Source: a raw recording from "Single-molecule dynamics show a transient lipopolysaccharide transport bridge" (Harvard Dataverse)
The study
The authors label one subunit at a time of the LPS transport machine (LptA, B, C, D or E), which carries LPS from the inner to the outer membrane, and film single molecules in bacteria (inferred to be live Escherichia coli).

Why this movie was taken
It is one of many 0.1 s-per-frame recordings for tracking molecules, here an uninduced control. The cells carry arabinose-inducible LptC(G153R), a mutant with disrupted binding to LptA, but received no arabinose; matching recordings are induced. Yellow to white: labelled LptC, an inner-membrane-anchored subunit (tag unknown; the file name says only "JF dye"). Blue: cell bodies from one phase-contrast still taken about 30 s earlier and repeated in every frame, so it cannot show change and may be offset. TIRF lights only the coverslip side of each cell. 150 frames, 0-15.2 s, start of a 51 s recording; 30.7 µm crop, 0.080 µm per pixel, smoothed, static background subtracted, fixed contrast, no bleach or drift correction. No stimulus. Bright objects saturate; spots can vanish by bleaching, blinking or leaving the lit zone, and some may be dye on glass.

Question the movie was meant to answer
How do labelled LptC spots behave over time in cells where the mutant is not induced?

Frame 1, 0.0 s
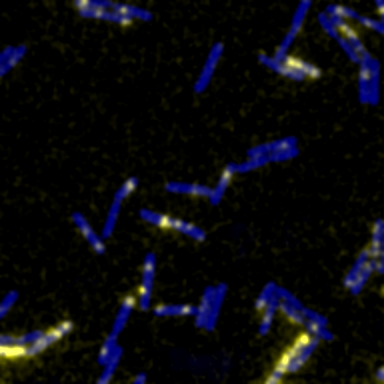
These rod-shaped bacteria, probably *E. coli*, must keep supplying LPS to the outer leaflet of their outer membrane. From other work, the ABC transporter LptB2FG uses ATP to extract LPS from the inner membrane and pass it to LptC, whose single helix anchors it there while its periplasmic domain docks onto LptA. LptA then bridges the periplasm to LptD/E in the outer membrane. An LptC within a complete bridge should be held nearly still, because outer-membrane proteins barely diffuse, whereas one outside a bridge should roam the inner membrane. Motion can therefore report assembly. G153R weakens the LptC–LptA joint; without arabinose little mutant should be made, so this recording gives the baseline, though leaky expression is possible.

At this first instant, labelled LptC is very unevenly distributed among cells. Many show one to a few separate spots along the flank or near a pole, some show none, and a few are bright along much of their length. The spots probably represent one or a few molecules in the lit envelope; the bright cells probably hold many more labelled copies or took up more dye, and cannot be resolved individually. One frame cannot separate bridged from mobile LptC; persistence and displacement will be the test.

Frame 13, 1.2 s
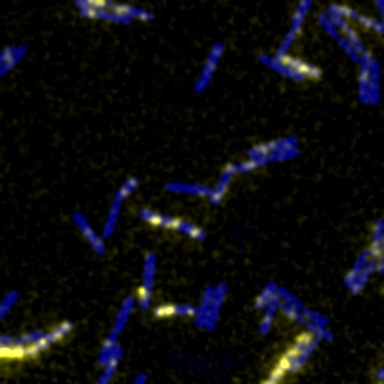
Labelled LptC already shows two behaviours, suggesting a mixed population of held and roaming molecules. In the small rod of the lower cluster, one dim LptC spot on the cell's midline keeps its place to within about 0.05 µm throughout. Beside another cell's flank, a brighter spot does the same, with a brief dip near 0.6 s. That is what LptC anchored through LptA to the outer membrane should do, though the flank spot lies at the cell's edge, so dye on the glass remains possible there.

Elsewhere LptC rearranges within tenths of a second. In the central cell, the brightest spot drifts about 0.4 µm toward mid-cell between 0.3 and 0.8 s; then, at 0.9 s, a bright spot appears roughly 1 µm nearer one pole. A one-helix membrane protein diffusing at about 0.4 µm²/s (PMC4276291) would cover only some 0.3 µm along the cell per 0.1 s, so this is more likely a different molecule. The short horizontal cell's polar signal brightens and resolves into changing peaks, probably several mobile copies overlapping.

A neighbouring cell's polar spot is strong until 0.4 s, about half as bright at 0.5-0.7 s and gone by 0.8 s, as if two copies bleached, blinked or left the lit membrane. That loss says nothing definite about bridge disassembly.

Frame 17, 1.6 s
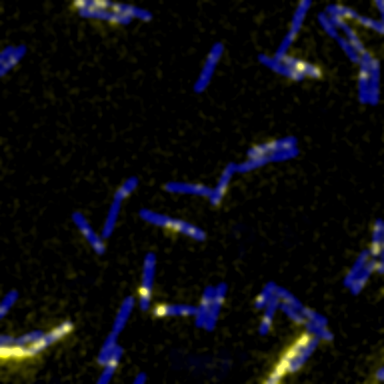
Labelled LptC keeps sorting into lasting and short-lived spots, but displacement still matters more than disappearance. In the central cell, the molecule near one pole weakens over about 0.4 s while shifting some 0.3 µm poleward, then is gone, which fits bleaching, slow inner-membrane movement or leaving the lit membrane. Toward the opposite end, LptC moves about 0.6 µm poleward between 1.3 and 1.5 s. A second peak is already lit about 0.9 µm behind it at 1.5 s, and by 1.6 s only one near this inner place remains. The poleward shift could be an unbridged molecule roaming; the apparent return is more likely the other copy.

In the short cell, the elongated polar signal shrinks to one compact spot that stays near the pole, so a neighbouring copy probably moved away or went dark. The flank spot also persists, still consistent with either bridged LptC or dye on glass.

Two adjacent cells, nearly dark at 1.2 s, each show a spot from 1.3 s that remains, dimmer, at 1.6 s. New synthesis is unlikely this quickly; LptC probably entered the lit membrane or its dye stopped blinking. A dark cell therefore need not lack labelled LptC.

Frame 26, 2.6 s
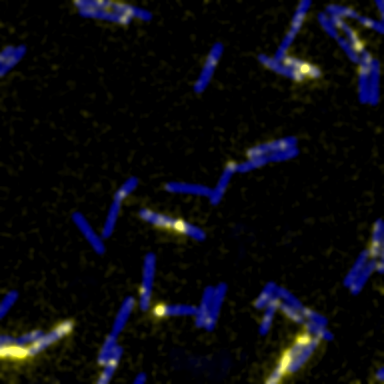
Some LptC is being held in place while other copies come and go. In the central cell, the mid-cell LptC spot settles to within about 0.1-0.2 µm from 1.8 s, weakens and blurs around 2.2 s, then is much brighter at 2.4 and 2.6 s without relocating. That fits LptC tethered through LptA to the outer membrane, with a dye recovering from a blink or a second copy arriving. The lower cluster's small rod still shows its single dim spot, unmoved since the start. The short cell's polar LptC also stays put for the full second, though polar confinement could restrict it too. The flank spot fades in place by 2.6 s, probably bleaching or blinking, which does not show release.

In the short linking cell, signal at one end gives way to a spot at the opposite end by 2.4 s, about 2.2 µm away. Both ends are faintly lit during the exchange, and inner-membrane diffusion is probably too slow for that distance in 0.2 s, so these are different molecules.

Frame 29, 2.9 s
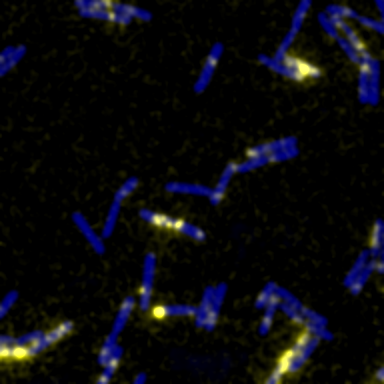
Held and transient LptC now appear side by side in the central cell, so these behaviours probably belong to different molecules within one envelope. The mid-cell LptC shifts about 0.25 µm at 2.7-2.8 s and otherwise stays put, which still broadly fits tethering through LptA. At 2.7 s a second bright spot appears about 1.5 µm away, spreads and dims at 2.8 s, and by 2.9 s lies near its starting place with another peak about 0.9 µm inward. That could be unbridged LptC moving in the inner membrane, although several blinking copies could look the same.

In the short linking cell, LptC signal returns at the end it had left while a weaker spot remains at the opposite end, supporting separate molecules over one crossing the cell. The flank spot persists and sharpens again, so its earlier fading was not complete bleaching. The short cell's polar LptC stretches briefly and shifts about 0.2 µm, which suggests local movement or overlapping copies rather than one strictly fixed molecule.

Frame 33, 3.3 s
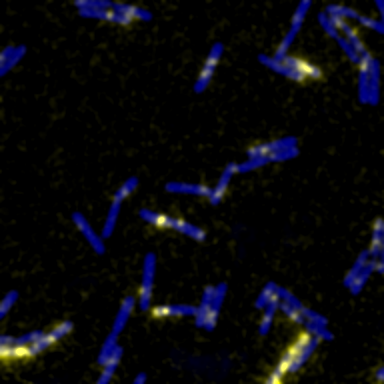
The isolated cell gives the first sign of LptC leaving a place where it was held. Its spot, near one site since about 1.8 s, roughly doubles in brightness by 3.0 s, as if a second copy joined. A streak then extends along the cell at 3.1 s, and by 3.3 s a second peak about 1.1 µm away is as bright as the first. One of two copies may have started to move through the inner membrane, although another dye could have switched on.

The short cell's polar LptC probably comprises at least two copies as well. A compact spot at 2.9-3.0 s elongates at 3.1 s, then splits into two dimmer peaks about 0.7 µm apart that hold position through 3.3 s. The inner one, roughly 0.45 µm from the original centre, could be a copy that diffused there or a neighbour switching on.

In the central cell, mid-cell LptC dims but stays within about 0.2 µm, which still fits a held copy. Signal nearer the pole barely shifts until 3.2 s, then moves about 0.25 µm; such a short pause cannot establish bridging. The flank spot drops to about half its brightness in one step at 3.3 s, so it held at least two dyes.

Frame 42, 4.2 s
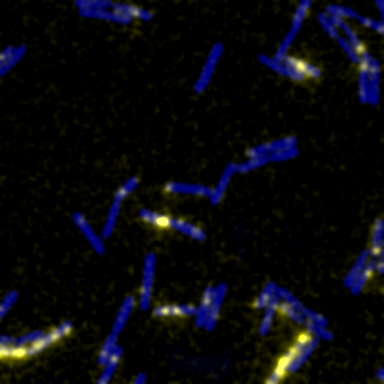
The isolated cell shows held LptC breaking into moving LptC, the clearest such change so far. Its long-lived spot gives way from 3.4 s to peaks that change place every frame and reach the far pole, up to about 2.3 µm away, by 4.0 s. The cell's summed light stays near three-quarters of its earlier level until about 3.7 s, so copies first spread along the lit inner membrane rather than going dark. It then declines to near nothing by 4.2 s. Release from LptA would look like this, although no bridge protein is seen.

Other LptC stays held. In the short cell, the inner peak keeps its place to within about 0.05 µm for 0.9 s while the polar one flickers, so my suggestion that it was moving off looks less likely than a held neighbour. A third peak, about 0.9 µm farther in, appears by 3.9 s and lasts. In the central cell, the spot nearer the pole brightens by 3.5 s after shifting about 0.4 µm toward mid-cell, drifts back by 3.9 s, then stays within about 0.1-0.2 µm; saturation prevents counting copies. The mid-cell spot fades to near background by 3.6-3.9 s, which does not show its tether broke.

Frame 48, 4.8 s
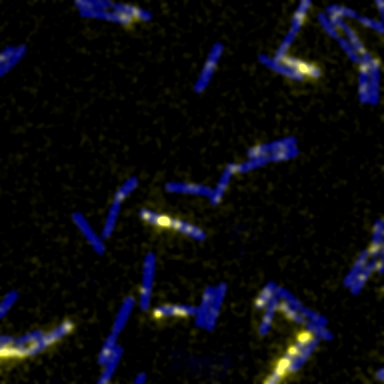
The short cell's inner LptC, held almost motionless for about a second, now moves and stops again. It leaves its place at 4.4 s and shifts poleward in successive steps, about 0.6 µm by 4.8 s, ending as a compact spot. Ordered steps of 0.1-0.25 µm per frame are better evidence for inner-membrane diffusion than isolated jumps, and correspond to roughly 0.1 µm²/s, slower than a lone one-helix protein (0.4 µm²/s, PMC4276291), as might suit LptC travelling with LptB2FG. A held copy detaching from LptA would do this, although switching between overlapping copies could mimic it. Its neighbour farther inward mostly stays within 0.2 µm, so one envelope carries moving and held LptC together.

In the central cell, the brightest LptC stays within about 0.1 µm for another 0.6 s, which fits a small tethered group; saturation prevents counting. Toward the far pole, weaker LptC appears at 4.4 s, lingers until 4.6 s, then gives way to peaks farther inward, consistent with an unbridged copy moving or different copies blinking.

An isolated cell, dark at 4.2 s, shows weak mid-cell LptC from 4.6 s, so its darkness did not mean every dye had bleached.

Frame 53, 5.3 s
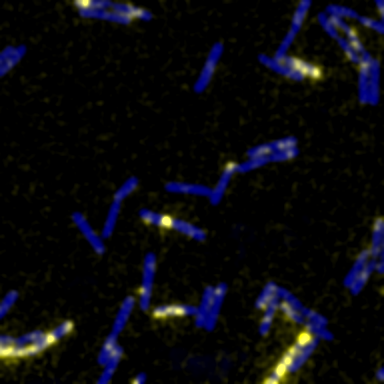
The central cell holds LptC at one main site while its neighbours go dark. The bright signal stays elongated until 5.1 s, then tightens to a compact spot that has shifted about 0.25 µm toward mid-cell. Losing one of several overlapping tethered copies would shift the apparent centre this way without the remaining LptC moving.

In the short cell, polar LptC stays within about 0.1 µm for the whole interval after its earlier poleward steps. That fits capture by LptA, but confinement at the pole could also explain it. In the long bright cell, diffuse signal at 4.9 s becomes a compact spot that barely moves through 5.3 s, perhaps a mobile copy slowing, or a dye switching on.

In the bright cell of the upper cluster, the peak stretches after 5.0 s and lies roughly 0.8-1 µm nearer the pole by 5.3 s, suggesting unbridged LptC moving or copies switching. The flank spot flares in place at 5.1-5.2 s, so its fluorophore was not lost; dye on glass remains possible.

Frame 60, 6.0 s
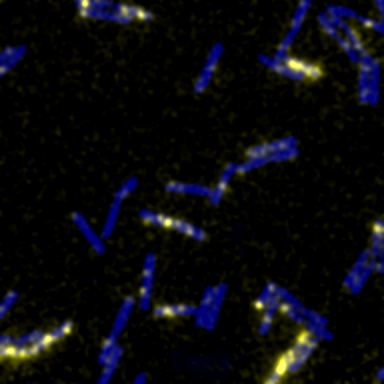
The central cell still holds LptC at its main site while copies in neighbouring cells redistribute. The bright signal dims and stretches at 5.5 s, recovers by 5.8 s and weakens again, yet its centre stays within about 0.1-0.2 µm after 5.4 s. That fits tethered LptC with fluctuating dyes or passing copies adding to the signal.

In the short cell, two peaks merge into an elongated signal at 5.4 s. One part drifts about 0.4 µm poleward, then holds from 5.8 to 6.0 s between the former positions. A dimmer copy farther inward, over 1 µm from it, moves steadily poleward by about 0.5 µm between 5.5 and 6.0 s. That ordered movement fits unbridged LptC diffusing in the inner membrane, and it weakens my suggestion of lasting polar capture.

In the linking cell, LptC appears near the opposite end by 5.7 s while the first end remains lit, again indicating separate molecules.

In the angled pair of the lower cluster, one LptC spot stays within about 0.2 µm from 5.8 s, while the other shifts about 0.4 µm at 6.0 s. These fit held and mobile copies, but the track is too short to establish bridging.

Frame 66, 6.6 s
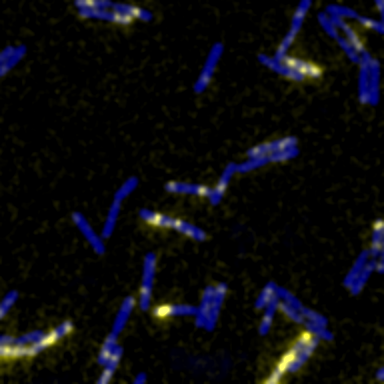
The central cell's main LptC site, occupied since about 3.5 s, stops behaving as one held group and its LptC spreads along the cell. Its peak weakens within about 0.1 µm until 6.2 s. At 6.3 s a second peak stands about 0.6 µm nearer the pole, and by 6.4 s one stands about 1 µm away, where the brightest LptC lies at 6.6 s, while a dimmer remnant stays at the old site. The cell's summed light falls by only about a fifth, so redistribution explains more of the change than copies going dark. Release of one copy from a tethered group would look like this, but dyes exchanging between sites could too.

In the short cell, LptC drifts about 0.4 µm poleward by 6.2 s, then stays within about 0.2 µm while brightening strongly from 6.4 s. The inner copy keeps moving poleward, reaching about 1 µm from this group before it disappears between 6.2 and 6.3 s. It may have joined the others or gone dark; a slowed molecule would also blur less.

In the angled pair, LptC at a cell tip dims, flares again at 6.3 s within about 0.1 µm and is lost by 6.5 s. That fits a held, blinking molecule, though dye on glass could do the same.

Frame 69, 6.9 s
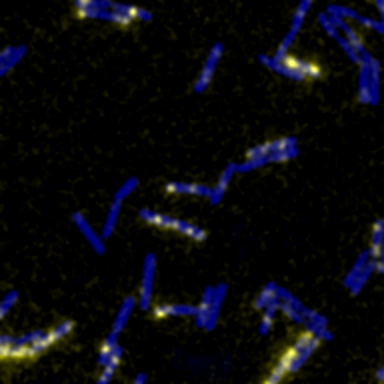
In the horizontal cell beside the central one, inner LptC moves while LptC at the outer end stays put, so held and mobile copies again share one envelope. The inner spot goes about 0.9 µm along the cell from 6.6 to 6.9 s, with intermediate positions and, at 6.8 s, a remnant behind it. That fits unbridged movement through the inner membrane, though overlapping copies switching could contribute. The outer-end spot stays within about 0.1-0.2 µm and strengthens, consistent with a held copy.

The short cell's polar LptC group stays within about 0.1 µm until 6.8 s, then its peak drops by at least a third in a single frame at 6.9 s, leaving a smaller peak about 0.25 µm nearer the tip and a weak trail inward. Several overlapping copies probably made up the brightness, but one dim frame cannot separate a blink, blurring by movement and lasting loss.

In the central cell, LptC near one pole dims almost in place, while a weak peak toward the other strengthens at almost the same place it has held since about 5.5 s. Its dimness is close to that of one copy, and its stillness fits a separate held site.

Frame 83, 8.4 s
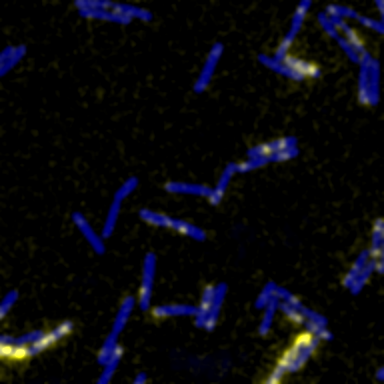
The lower cluster's small rod loses the LptC spot that had sat on its midline since the start, ending the longest steady hold in any cell. It kept its place to within about 0.05 µm, at constant low brightness, for 8.2 s, then vanished in one frame at 8.3 s. One step fits a single dye bleaching, a long blink or LptC leaving; no moving copy as bright replaces it. Stillness like this, far below inner-membrane diffusion, fits LptC docked through LptA, although dye stuck beneath the cell is not excluded.

The central cell carries two dim, traceable copies. One drifts about 0.6 µm toward mid-cell after 7.4 s, pausing near one place from 7.6 to 8.3 s; the other settles at mid-cell from about 7.7 s. The brighter peaks around them come and go.

In the short cell, polar LptC recovers by 7.1 s, moves about 0.6 µm poleward by 7.8 s, falls by 7.9 s, partly returns at 8.0-8.2 s and weakens again, probably mobile copies pausing at the pole or held copies blinking. At the horizontal cell's outer end, LptC keeps reappearing at nearly the same place until 8.2 s. In the upper-left cluster, one copy stays near one place until 7.7 s, shifts about 0.5 µm, and is lost by 8.2 s.

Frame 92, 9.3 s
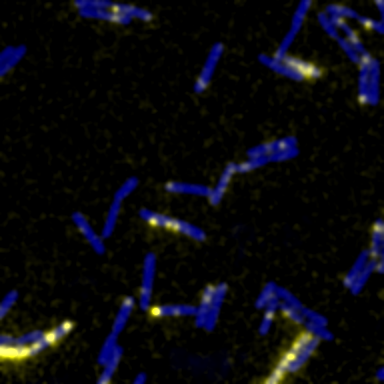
In the central cell, one dim LptC copy stays at mid-cell through the whole interval to within about 0.05 µm, as still as the flank spot, while another continues to drift inward, roughly 0.5 µm in all. That fits docked and undocked LptC in one envelope. Brighter peaks come and go around them.

The short cell gathers labelled LptC at its pole again. Its weak, stretched signal tightens by 9.0 s into one spot that brightens through 9.3 s while moving no more than about 0.2 µm. Mobile copies may be slowing or being captured through LptA, but dyes switching on among already held copies would look similar, and the pole itself confines movement.

In the long bright cell, diffuse LptC gives way to a compact spot that stays within about 0.3 µm from 8.8 s, then to a second at the tip. This fits LptC slowing at separate sites in a well-labelled envelope. The isolated cell shows LptC near one pole from 8.7 s, shifting about 0.2 µm. The diagonal cell beside the flank spot has LptC at its tip from about 8.6 s, while one about 4 µm away disappears, so these are different molecules. At the horizontal cell's outer end, LptC returns in place from 8.8 s, so its near-darkness at 8.4 s was not complete bleaching.

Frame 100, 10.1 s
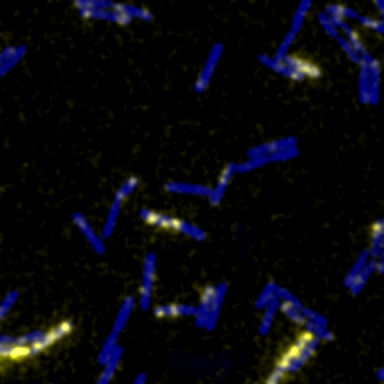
The isolated cell now gives a clean view of one LptC copy being held. From 9.5 s its dim spot near one pole stays within about 0.05 µm in a nearly empty envelope, which fits docking through LptA, though the pole also limits movement.

The short cell's polar LptC loses most of its brightness without first leaving the pole, and the cell's summed light falls with it, so this gathering ends mainly by copies going dark or leaving the lit membrane. The signal falls sharply by 9.6 s, then a weaker spot stays within about 0.1 µm until 10.0 s, which fits at least one LptC still held. By 10.1 s a peak lies about 0.4 µm inward. A separate copy about 1 µm beyond it has kept its own place since 9.4 s and strengthens.

In the long bright cell, tip LptC flickers in place throughout. The inner spot dims by 9.7-9.9 s but remains within about 0.2 µm and recovers by 10.1 s, so holding with fluctuating dyes is still likely there. LptC at the horizontal cell's outer end disappears by 9.6 s and stays dark, while a previously dark bent cell shows spots at its tip and bend, probably copies entering the lit membrane or dyes recovering. The flank spot persists.

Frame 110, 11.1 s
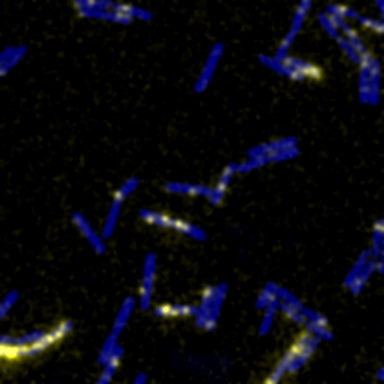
The central cell and the long bright cell each hold LptC at a site that can brighten and dim without moving, supporting local tethering in this uninduced baseline. In the central cell, LptC near one pole is very bright at 10.3-10.7 s, then weakens within about 0.1-0.2 µm of the same place. In the long cell, LptC about 1.6 µm inward from the tip spot strengthens by 10.3 s and keeps its place to within about 0.1-0.2 µm through 11.1 s, dimming only slightly. Both fit copies docked through LptA while their dyes, or passing copies, change the signal; neither shows release.

The short cell shows the opposite behaviour. Its inner copy, near one place since 9.4 s, moves about 0.6 µm poleward in two successive steps between 10.9 and 11.1 s, leaving its old site empty. That fits held LptC becoming mobile in the inner membrane, although switching between copies is possible.

The isolated cell's held spot vanishes by 10.3 s, which does not show release. LptC at the horizontal cell's outer end returns from 10.3 to 10.6 s, so its disappearance at 9.6 s was not complete bleaching. In the bent cell, LptC at the bend abruptly doubles at 10.9-11.0 s, as if a second copy joined, while the tip goes dark by 11.1 s; both were lit at 10.9 s.

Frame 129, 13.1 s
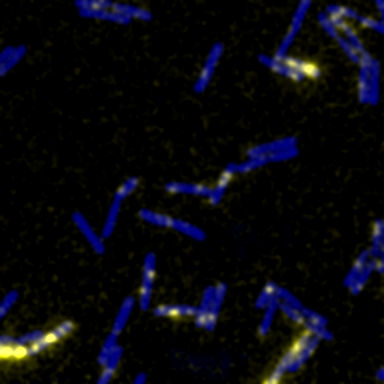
The central cell draws its LptC signal into one mid-cell site and then loses it, more like held copies going dark than departing along the lit face. Three peaks at 11.1 s give way to one very bright, compact spot by 11.7 s, perhaps mobile copies converging or different dyes lighting. The site lies within about 0.1 µm of the place held at 1.7-2.9 s and keeps its position until 12.6 s as it weakens. The cell's summed light falls to about a third, which fits LptC docked through LptA and bleaching or blinking; only a dim copy about 0.7 µm away persists at 13.1 s.

The long bright cell holds LptC even longer: its inner site stays within about 0.2 µm throughout, with no net shift in the last 2 s. Several copies probably contribute, since it is nearly saturated.

In the short cell, the main LptC peak now lies about 0.6 µm inward of its 11.1 s position and recurs within about 0.25 µm at 12.0, 12.8 and 13.1 s, so holding is not confined to the pole. In the apex cell of the lower cluster, LptC shifts about 0.4 µm by 12.8 s and again by 13.1 s, possibly slow unbridged movement.

The bent cell loses its LptC at the bend by 12.0 s, while LptC returns at the horizontal cell's outer end.

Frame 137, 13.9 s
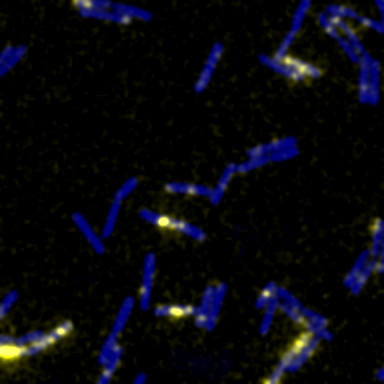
The central cell's LptC reappears and moves, so bleaching alone does not explain the earlier darkness; dyes probably recovered from blinking, or fresh copies entered the lit membrane. A bright spot rises at 13.3-13.4 s about 0.9 µm poleward of the dim remnant, then shifts toward mid-cell in small ordered steps, about 0.45 µm between 13.5 and 13.9 s, becoming compact and very bright on the way. Such slow, ordered movement fits unbridged LptC, perhaps still joined to LptB2FG, rather than a fixed bridge; several copies switching in sequence could imitate it. A weaker peak about 1.5 µm away stays within about 0.1 µm from 13.5 s, which fits a separate held copy.

In the short cell, inner LptC dims at 13.4-13.6 s, then brightens strongly within about 0.4 µm, again suggesting local holding with fluctuating dyes or added copies.

In the long bright cell, the compact LptC spot held for several seconds weakens and spreads after 13.3 s, and another strengthens about 1 µm nearer the tip by 13.8 s, through movement or switching copies. The linking cell's LptC spot is lost abruptly after 13.4 s, which does not show release.

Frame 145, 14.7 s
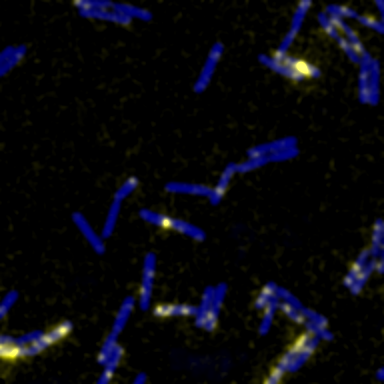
The central cell's moving LptC comes to rest. Its main spot covers a last 0.25 µm toward mid-cell by 14.2 s, then stays within about 0.1 µm to 14.7 s, still compact. Movement followed by arrest is what capture of a roaming LptC by LptA would look like, although a local cluster or a short chance pause could do the same. The weaker peak 1.5 µm away shifts slightly and fades out, so the two sites change independently.

In the bright cell of the upper cluster, several LptC peaks give way by 14.3 s to one very bright spot whose centre shifts about 0.4 µm by 14.7 s. Mobile copies may have gathered there, or dyes at neighbouring sites lit up as others went dark; it is not one fixed site.

The short cell's inner LptC holds position until 14.4 s beside a separate outer peak, then fades as the outer one flares at 14.5-14.6 s. Because both were lit together, this needs no molecule to travel between them.

LptC reappears at the bent cell's tip from 14.2 s and stays within about 0.05 µm, so its earlier darkness was not loss of every dye.

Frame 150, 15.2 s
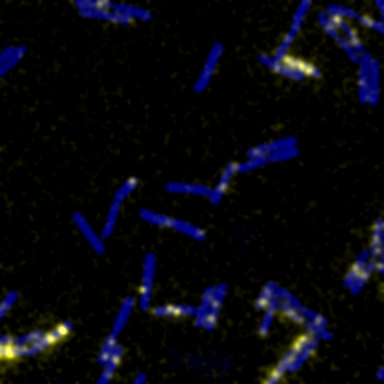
Labelled LptC in the central cell goes dark where it had come to rest. Its bright spot falls steeply after 14.8 s and leaves only faint signal within about 0.3 µm, and the cell's summed light drops to roughly a quarter. The copies therefore did not simply spread along the lit face; bleaching, blinking or passing to the unlit side could each do this, and none shows release from LptA. A weak spot near the opposite pole at 15.1 s, over 2.5 µm away, is probably another copy.

In the bright upper-cluster cell, LptC stays compact until 15.0 s, then becomes a band roughly 2 µm long within 0.2 s. Dimming of a dominant group could expose mobile neighbours, so the earlier "gathering" need not mean stable capture. The short cell's polar LptC gives way to peaks about 1 µm inward, through movement or switching copies.

LptC at the bent cell's tip stays put throughout, as does the flickering flank spot, which may still be dye on glass. This baseline thus shows long-lived local holding alongside copies that move, and a few that appear to pass from one state to the other, but does not itself prove that bridges hold them.

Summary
From other work, LptB2FG extracts LPS from the inner membrane and passes it to LptC, which docks onto LptA to form a bridge to LptD/E in the outer membrane. Inner-membrane proteins generally diffuse through the cell, but take on the restricted motion of outer-membrane proteins when linked to them (PMC5852019). A bridged LptC should therefore be nearly still; an unbridged one should roam.

Labelled LptC did both. The steadiest spot, on the midline of the small rod in the lower cluster, stayed within about 0.05 µm from 0 to 8.2 s at constant low brightness, then vanished in one step. Dim single spots in the isolated cell (9.5-10.2 s) and the central cell (about 7.7-9.7 s) were equally still, and the long bright cell kept one bright site from 8.7 to 13.4 s. Other LptC moved in ordered steps: 0.6 µm in the short cell at 4.4-4.8 s and again at 10.9-11.1 s, 0.9 µm in the horizontal cell at 6.6-6.9 s, and about 0.75 µm in the central cell at 13.4-14.2 s, where it then stopped. In the isolated cell, a held spot broke into moving peaks at 3.1-4.1 s while most of its light at first remained. Total light fell only about a fifth in 15 s, so bleaching alone rarely explains the many losses; blinking, blurring by movement and leaving the lit zone also matter.

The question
Largely answered descriptively. Without induction, LptC spots range from sites still to within 0.05 µm for one to eight seconds to spots that step along the cell at roughly 0.1 µm²/s or vanish within tenths of a second, and a few change from one state to the other. This is compatible with bridged and unbridged LptC coexisting. Matching recordings support LptA docking as the main holder: unsaturated spots stayed within 0.08 µm for a second in 24-28% of tracked stretches in two uninduced recordings, against 3-4% in three induced ones. Still, overlapping copies and polar confinement blur many tracks, some still spots (the flank spot especially) may be dye on glass, few recordings were compared, and nothing here shows LptA or LptD/E. No bridged fraction or lifetime can be given.

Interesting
1. LptC seems to switch state: held then moving (isolated cell, 3.1-3.6 s; short cell, 4.4 and 10.9 s) and moving then held (central cell, 14.2 s). This could be docking to and release from LptA. The movement is visible; the cause is a guess, and exchange between overlapping copies could mimic it. Test with sparser labelling, two-colour LptC and LptD, and the induced mutant.

2. LptC returns to the same places: the central cell's mid-cell site (1.7-2.9 and 11.7-12.6 s), the long bright cell's inner site (5.0-6.2 and 8.7-13.4 s), the horizontal cell's outer end (8.8 and 10.3 s) and the bent cell's tip (14.2 s). These could be preferred docking sites or held molecules with blinking dyes. Return is clear; cause uncertain. Test by co-imaging LptD and measuring the dye's blinking in fixed cells.

3. Spots change by twofold steps in place: the flank spot halves at 3.3 s, the isolated cell's doubles by 3.0 s and the bent cell's by 11.0 s. One site may hold one or two copies, perhaps neighbouring bridges, but a dye switching on would look similar. Moderate confidence in the steps, low in the cause. Test by step-counting with unsaturated intensities.

4. Labelled LptC differs strongly between cells, and bright cells stay bright from 0 to 15.2 s. This could reflect uneven expression, leaky induction or dye uptake through a weakened outer membrane. The difference is clear; its cause is not. Test with unlabelled-strain controls and a permeability probe.

